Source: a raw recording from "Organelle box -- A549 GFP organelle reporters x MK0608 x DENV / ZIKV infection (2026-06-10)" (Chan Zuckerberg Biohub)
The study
Live human lung adenocarcinoma cells (A549), carrying one GFP organelle marker and one mCherry virus reporter per well, are filmed with or without dengue or Zika virus, and with MK-0608, an inhibitor of viral genome replication, or its solvent DMSO.

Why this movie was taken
It is one of several fields of well 01, an uninfected control with 30 µM MK-0608; fields may overlap and are not independent replicates. Companion movies show uninfected cells in DMSO and Zika-infected cells with DMSO or drug. Top left: GFP-G3BP1, a stress-granule marker (maximum projection, perhaps not the whole cell depth). Top right: label-free phase, one plane. Bottom left: mCherry pAL17, a Zika translocation sensor; from general knowledge, such sensors sit in the endoplasmic reticulum and move into the nucleus when cut by the viral protease. Bottom right: merge, GFP green, mCherry magenta. Spinning-disk confocal, 0.352 µm per pixel, four frames at 0, 6, 12 and 18 h after the first; cells can move, divide or detach unseen between frames. Fluorescence has gamma 0.7 and fixed contrast, and the brightest parts can saturate; bleaching, drift and focus are uncorrected.

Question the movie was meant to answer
Without virus but with the drug, how do G3BP1, the sensor and the cells look over 18 h, and does anything change?

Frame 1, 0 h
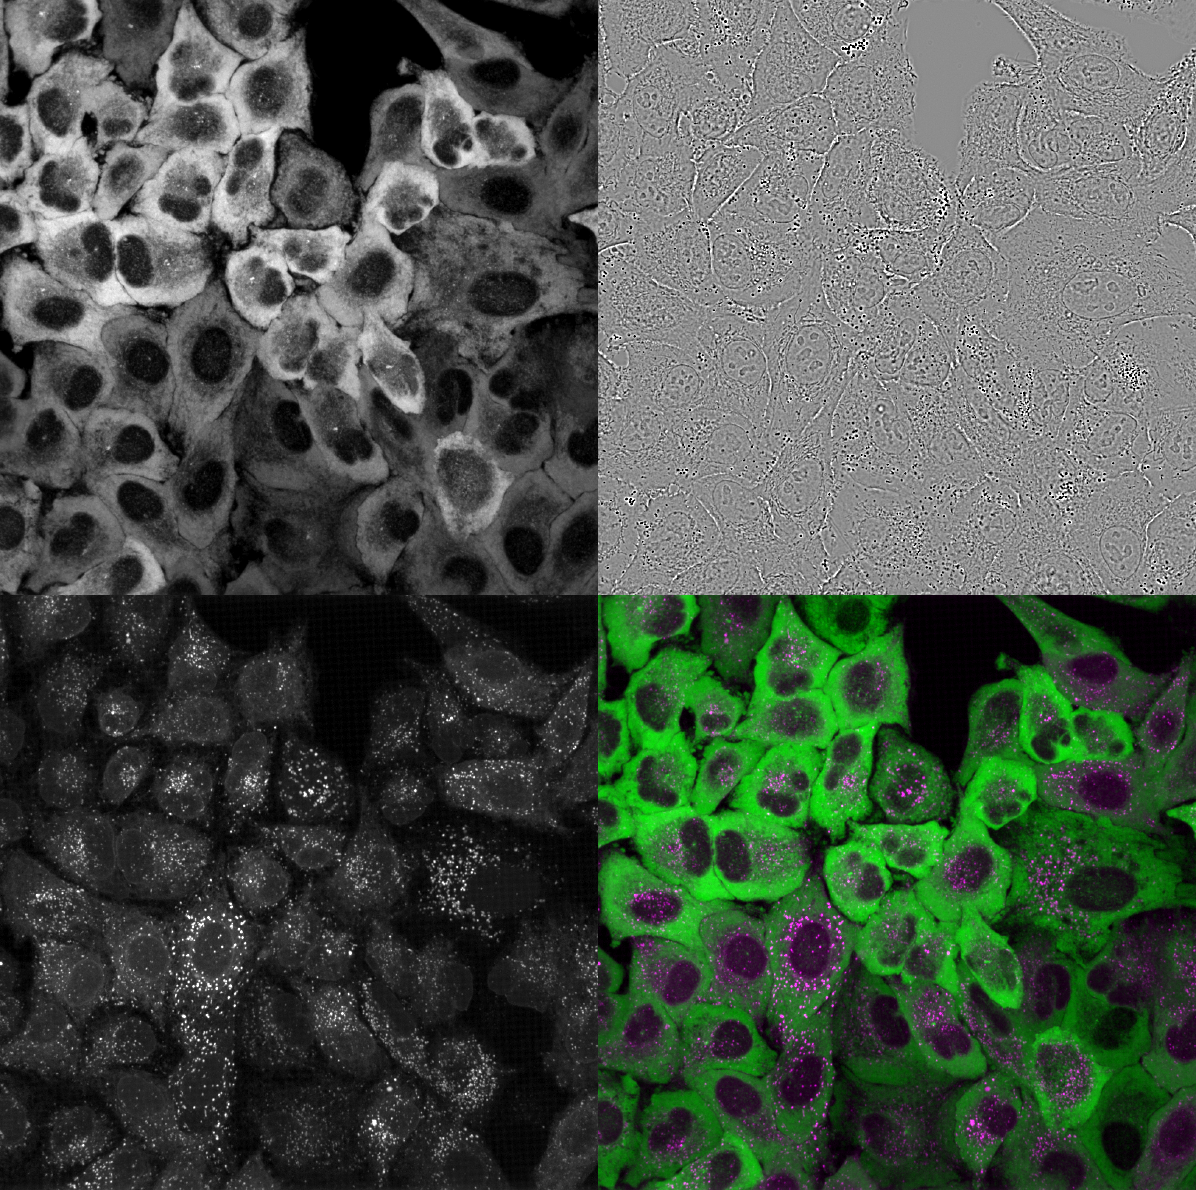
These A549 lung epithelial cells report on two antiviral-relevant systems. G3BP1 is a cytosolic RNA-binding protein; from other work, mRNA released from ribosomes when stress stalls translation drives it to condense into stress granules (PMC10824102). The pAL17 sensor is expected to stay tethered to the ER until the Zika protease cuts it and frees mCherry to enter the nucleus, as in a similar published reporter (PMC9640912). MK-0608 is a nucleoside analogue that, as its triphosphate, blocks the viral RNA polymerase (PMC4862633). With no virus here, its intended target is absent, so this well asks whether the drug itself disturbs the cells or either reporter.

At this first time point, G3BP1 is mostly dispersed through the cytoplasm and excluded from nuclei, which suggests no widespread stress-granule response. Some cells hold a few small bright G3BP1 foci, too sparse to identify confidently as stress granules. G3BP1 level varies greatly between neighbours, probably reflecting reporter expression and cell thickness. The sensor shows two pools. Bright cytoplasmic puncta, often near the nucleus, may be lysosomes retaining resistant mCherry, or aggregates. A dimmer haze outlines many nuclei with a fine rim and fades outward, as expected for sensor in the nuclear envelope and the ER continuous with it. Most nuclei also carry faint diffuse sensor, a baseline that cannot come from viral cleavage. The cells are spread and adherent in a nearly confluent sheet with two open gaps, the larger about 1,700 µm², and several have lobed or multiple nuclei.

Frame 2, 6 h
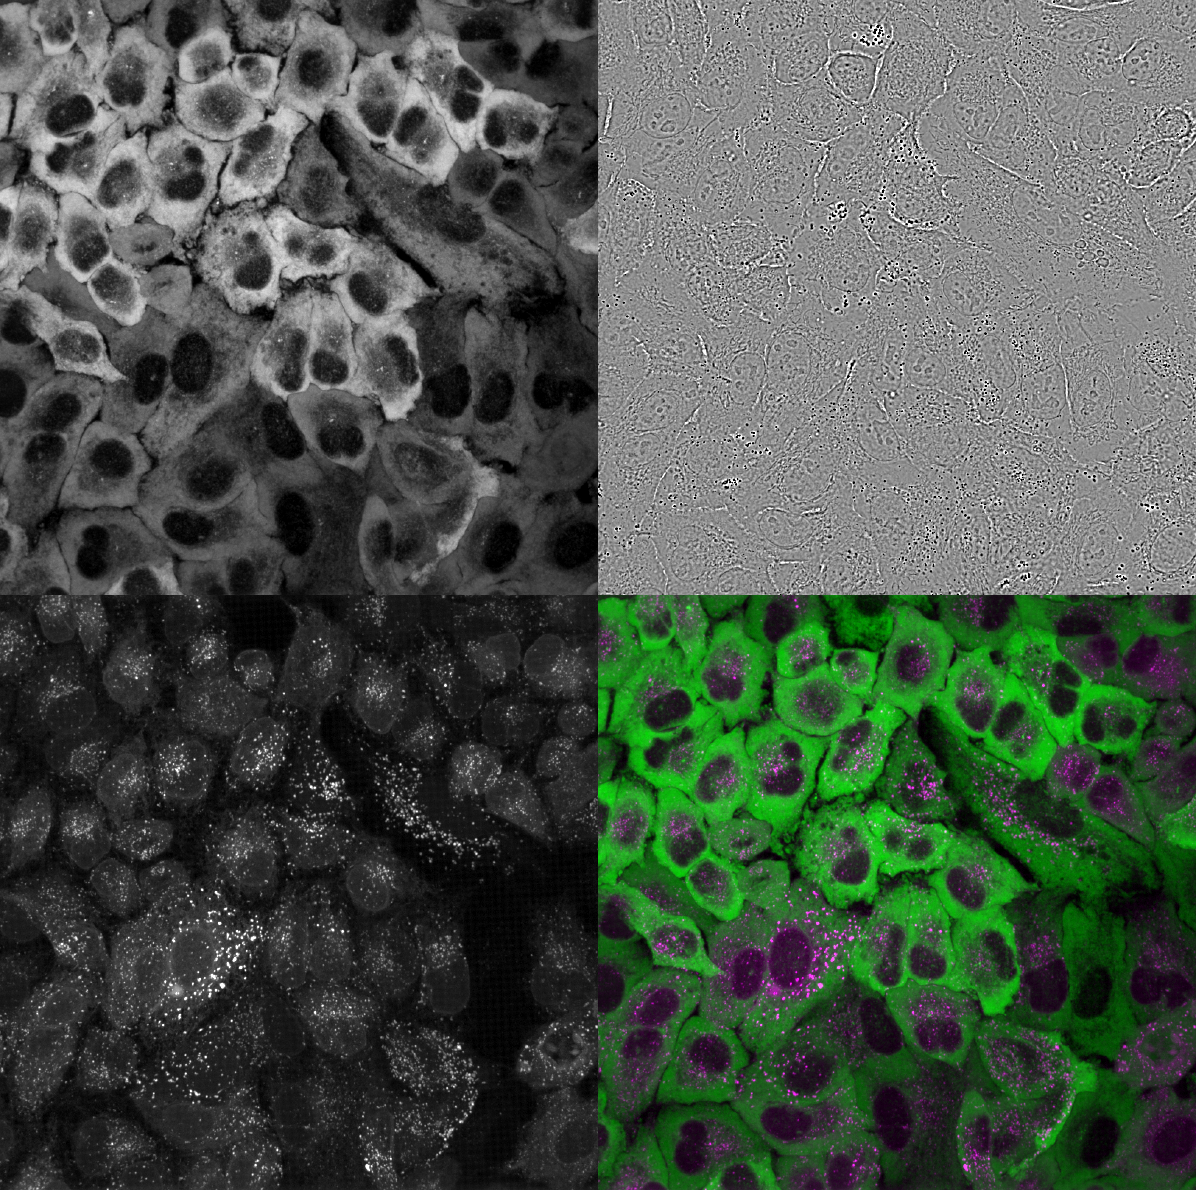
The A549 sheet has closed its gaps, so these drug-treated cells can still crawl, spread and rearrange. Cells from both sides now meet across the larger former opening, probably through lamellipodial migration into free space. The large flat cell has probably joined in: its nucleus has moved about 30 µm toward the old opening, and the cell has stretched from roughly 60 to 105 µm, one end reaching into that space. The narrow slit along one flank suggests adhesions to those neighbours have let go.

Several cells are also probably dividing. Two small adjacent cells have G3BP1 throughout, no nuclear outline and a dark central bar each, either sisters separating their chromosomes or two mitotic neighbours. Elsewhere, a rounded sensor-rich cell has lost G3BP1 exclusion, while its sensor and puncta ring a darker centre, as membranes do around a mitotic spindle. Entry into mitosis shows that the drug has not blocked the cell cycle outright.

In interphase cells G3BP1 stays dispersed in the cytoplasm, with only sparse small foci, so moving and dividing come without a widespread stress-granule response. The sensor remains in puncta. In what is probably the same strongly labelled cell, they have shifted from around the nucleus mostly to one side, as mobile vesicles could, though aggregates carried with the cytoplasm remain possible. Nuclear sensor signal is still faint, with no clear new accumulation.

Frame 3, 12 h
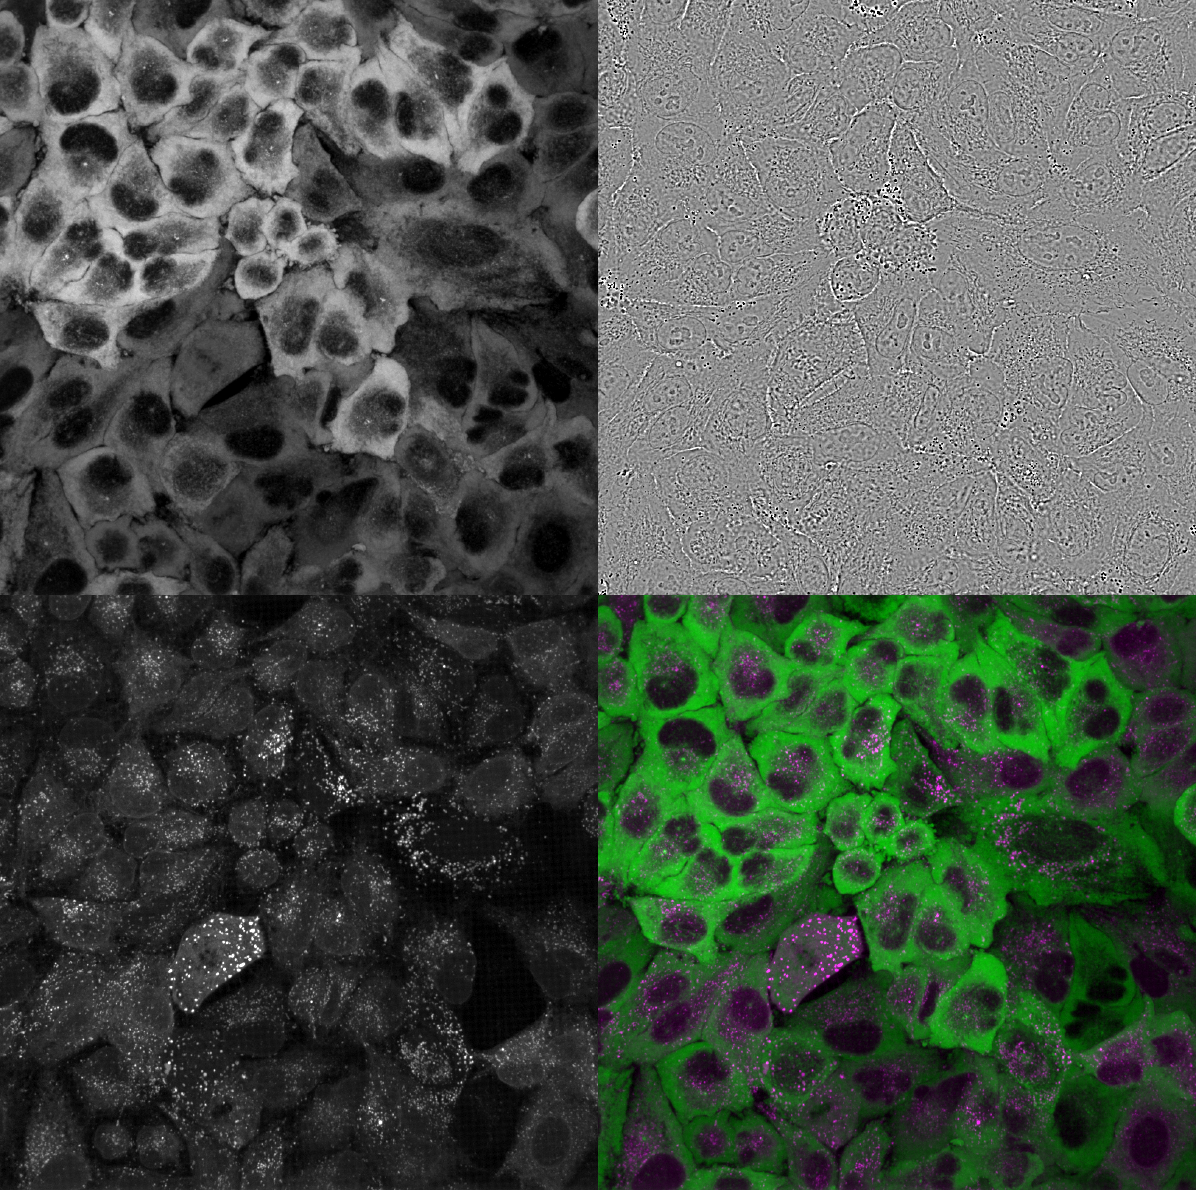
More drug-treated cells are probably in mitosis or newly divided. The strongly sensor-labelled cell, likely the same one as before, has pulled into a compact body with a gap along one flank. G3BP1 and diffuse sensor now fill it without a nuclear outline, apart from a faint central bar, as expected when the nuclear envelope breaks down around aligned chromosomes. Its puncta are scattered through the cell and crowd toward the edge. This mixing should not be read as protease-driven nuclear translocation. A second cell nearby shows the same state, with G3BP1 throughout and a bar that excludes the sensor.

Earlier divisions have probably finished. Where the rounded sensor-rich cell lay at 6 h, two neighbouring nuclei now exclude G3BP1 and carry diffuse sensor. Four compact, G3BP1-bright cells occupy the site of the small mitotic-looking pair and its two neighbours. Four other small, rounded, nucleated cells cluster where two larger ones lay, perhaps new daughters, though blebbed edges and granular phase texture leave stress or partial detachment possible. The elongated cell has probably shortened and spread again around a large oval nucleus, so its stretch was temporary. Elsewhere G3BP1 remains dispersed with sparse foci, and interphase nuclei show no general sensor gain.

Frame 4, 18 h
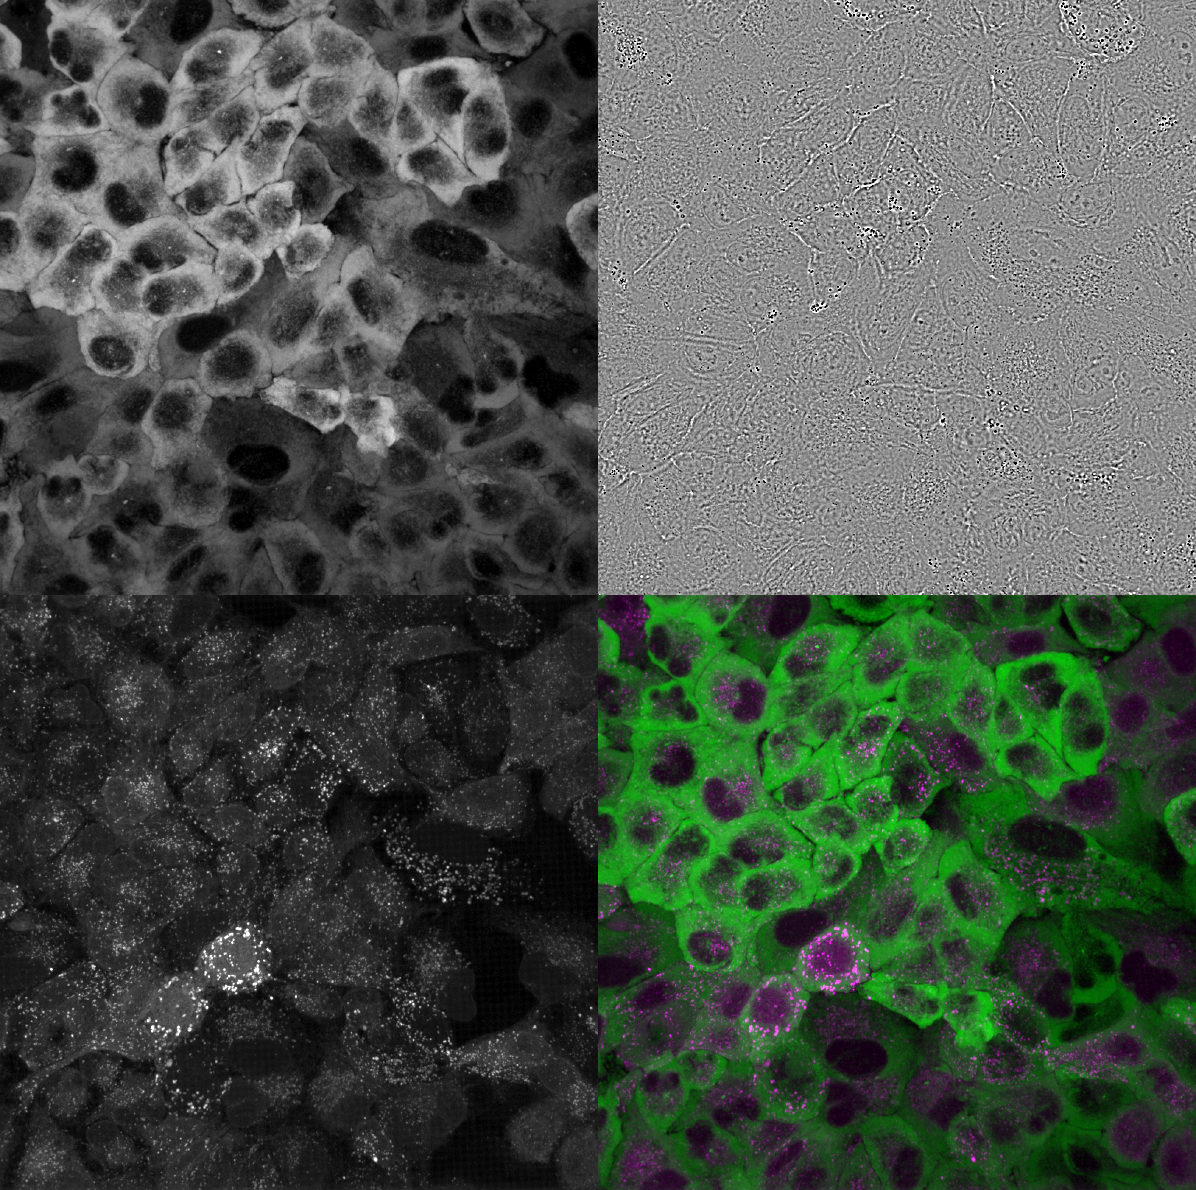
The strongly sensor-labelled cell has probably completed division: two adjacent cells now carry its bright puncta, each with a re-formed nucleus that excludes G3BP1 again. This supports the mitotic reading at 12 h. Both nuclei also hold clear diffuse sensor, about twice the level in the parent nucleus at 0 and 6 h. Between puncta the cytoplasm has brightened less, so nuclear signal has gone from about 0.8 of the cytoplasm to slightly above it. Since G3BP1 is shut out, simple leftover mixing is not enough; soluble mCherry fragments or any import signal on the sensor could let it stay or enter. This balance is ordinary for the sheet, however, where most nuclei about match their surrounding cytoplasm; the daughters stand out because they hold so much sensor. With no virus, a bright nucleus alone is therefore not proof of viral cleavage.

The four small rounded cells have largely flattened into the sheet, which favours new daughters over dying cells. Elsewhere, two small, irregular, G3BP1-rich cells lie where one larger cell sat, perhaps another division, though the ragged one could be stressed. At least one more cell, beside the daughter pair, again lacks a nuclear outline and has a dark centre in the sensor, so mitosis probably continues.

G3BP1 elsewhere remains dispersed, with no increase in its sparse foci. Over 18 h, drug-treated cells moved, spread and probably divided repeatedly without a widespread stress-granule response; subtler effects need matched counts against DMSO.

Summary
G3BP1 is a cytosolic RNA-binding protein that, in other work, condenses into stress granules when stalled translation releases mRNA (PMC10824102). The pAL17 sensor is expected to stay on the ER until the viral protease frees its mCherry for nuclear entry. With no virus, MK-0608's intended target is absent. At 0 h, A549 cells formed a nearly confluent sheet with two open gaps; G3BP1 was mostly dispersed outside nuclei, and the sensor was in bright puncta plus a dimmer haze with nuclear rims. By 6 h the cells had closed the gaps, probably by crawling, and a large flat cell had stretched toward the larger one; by 12 h it had probably spread again. Probable mitotic cells appear at 6, 12 and 18 h. Among them, the strongly sensor-labelled cell had lost its nuclear outline and showed a central bar at 12 h; by 18 h two adjacent cells carried its bright puncta around nuclei that excluded G3BP1, probably its daughters. A cluster of small rounded cells at 12 h had largely flattened by 18 h. G3BP1 foci stayed sparse and did not increase.

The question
Largely answered for obvious effects. All four frames show G3BP1 mainly cytoplasmic and diffuse, without a widespread stress-granule response, although sparse foci cannot be classified and brief granules between frames would be missed. The sensor stays punctate with a faint ER-like haze and low nuclear signal; one probable daughter pair at 18 h has brighter nuclei, which cannot come from Zika cleavage. The cells stay adherent, move, close the gaps (0 to 6 h) and probably divide throughout, so the drug neither collapses the culture nor blocks mitosis outright. Two uninfected DMSO fields look alike: dispersed G3BP1, sensor puncta, low nuclear sensor, mitotic cells and lobed nuclei, and one also closes gaps by 6 h. A Zika-infected DMSO field shows what a response looks like: its brightest G3BP1 foci rise from 7 to 296 by 18 h, against 11 to 2 here, and its median nuclear-to-cytoplasmic sensor ratio rises from about 1.2 to above 2, while here it stays near 1.1 to 1.2. Small effects on growth, fluorescence or rare stress still need division counts, independent wells and bleaching and focus controls.

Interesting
First, both probable daughter nuclei hold about twice the parent's nuclear sensor at 18 h while excluding G3BP1. Mitotic mixing followed by retention or import of mCherry fragments could explain it. Their nuclear-to-cytoplasmic ratio, about 1.1 to 1.3, is ordinary for this field and well below the infected median, so false positives threaten a score based on nuclear brightness more than one based on the ratio. The signal is clear; the cause is a guess from one pair. Film divisions every few minutes with a nuclear marker, and blot for sensor fragments.

Second, the sensor's bright puncta persist through the probable mitosis and appear in both daughters, alongside the ER-like haze. They also occur in DMSO, so the drug is not needed for them. They could be lysosomes, since some red fluorescent proteins are cut from their fusion partners and accumulate there (PMC10085801, in worms), or aggregates. I am confident of the puncta, not their identity; test with LysoTracker, LAMP1 and ER markers, and lysosomal inhibition.

Third, many cells have lobed or apparently multiple nuclei from 0 h onward. The same shapes in DMSO make drug exposure an unnecessary explanation; failed division or the background of this reporter line are likelier. Shape is clear, but overlap can mimic multinucleation, and frequencies were not compared. Count them in DMSO and untreated parental cells using DNA and membrane stains.

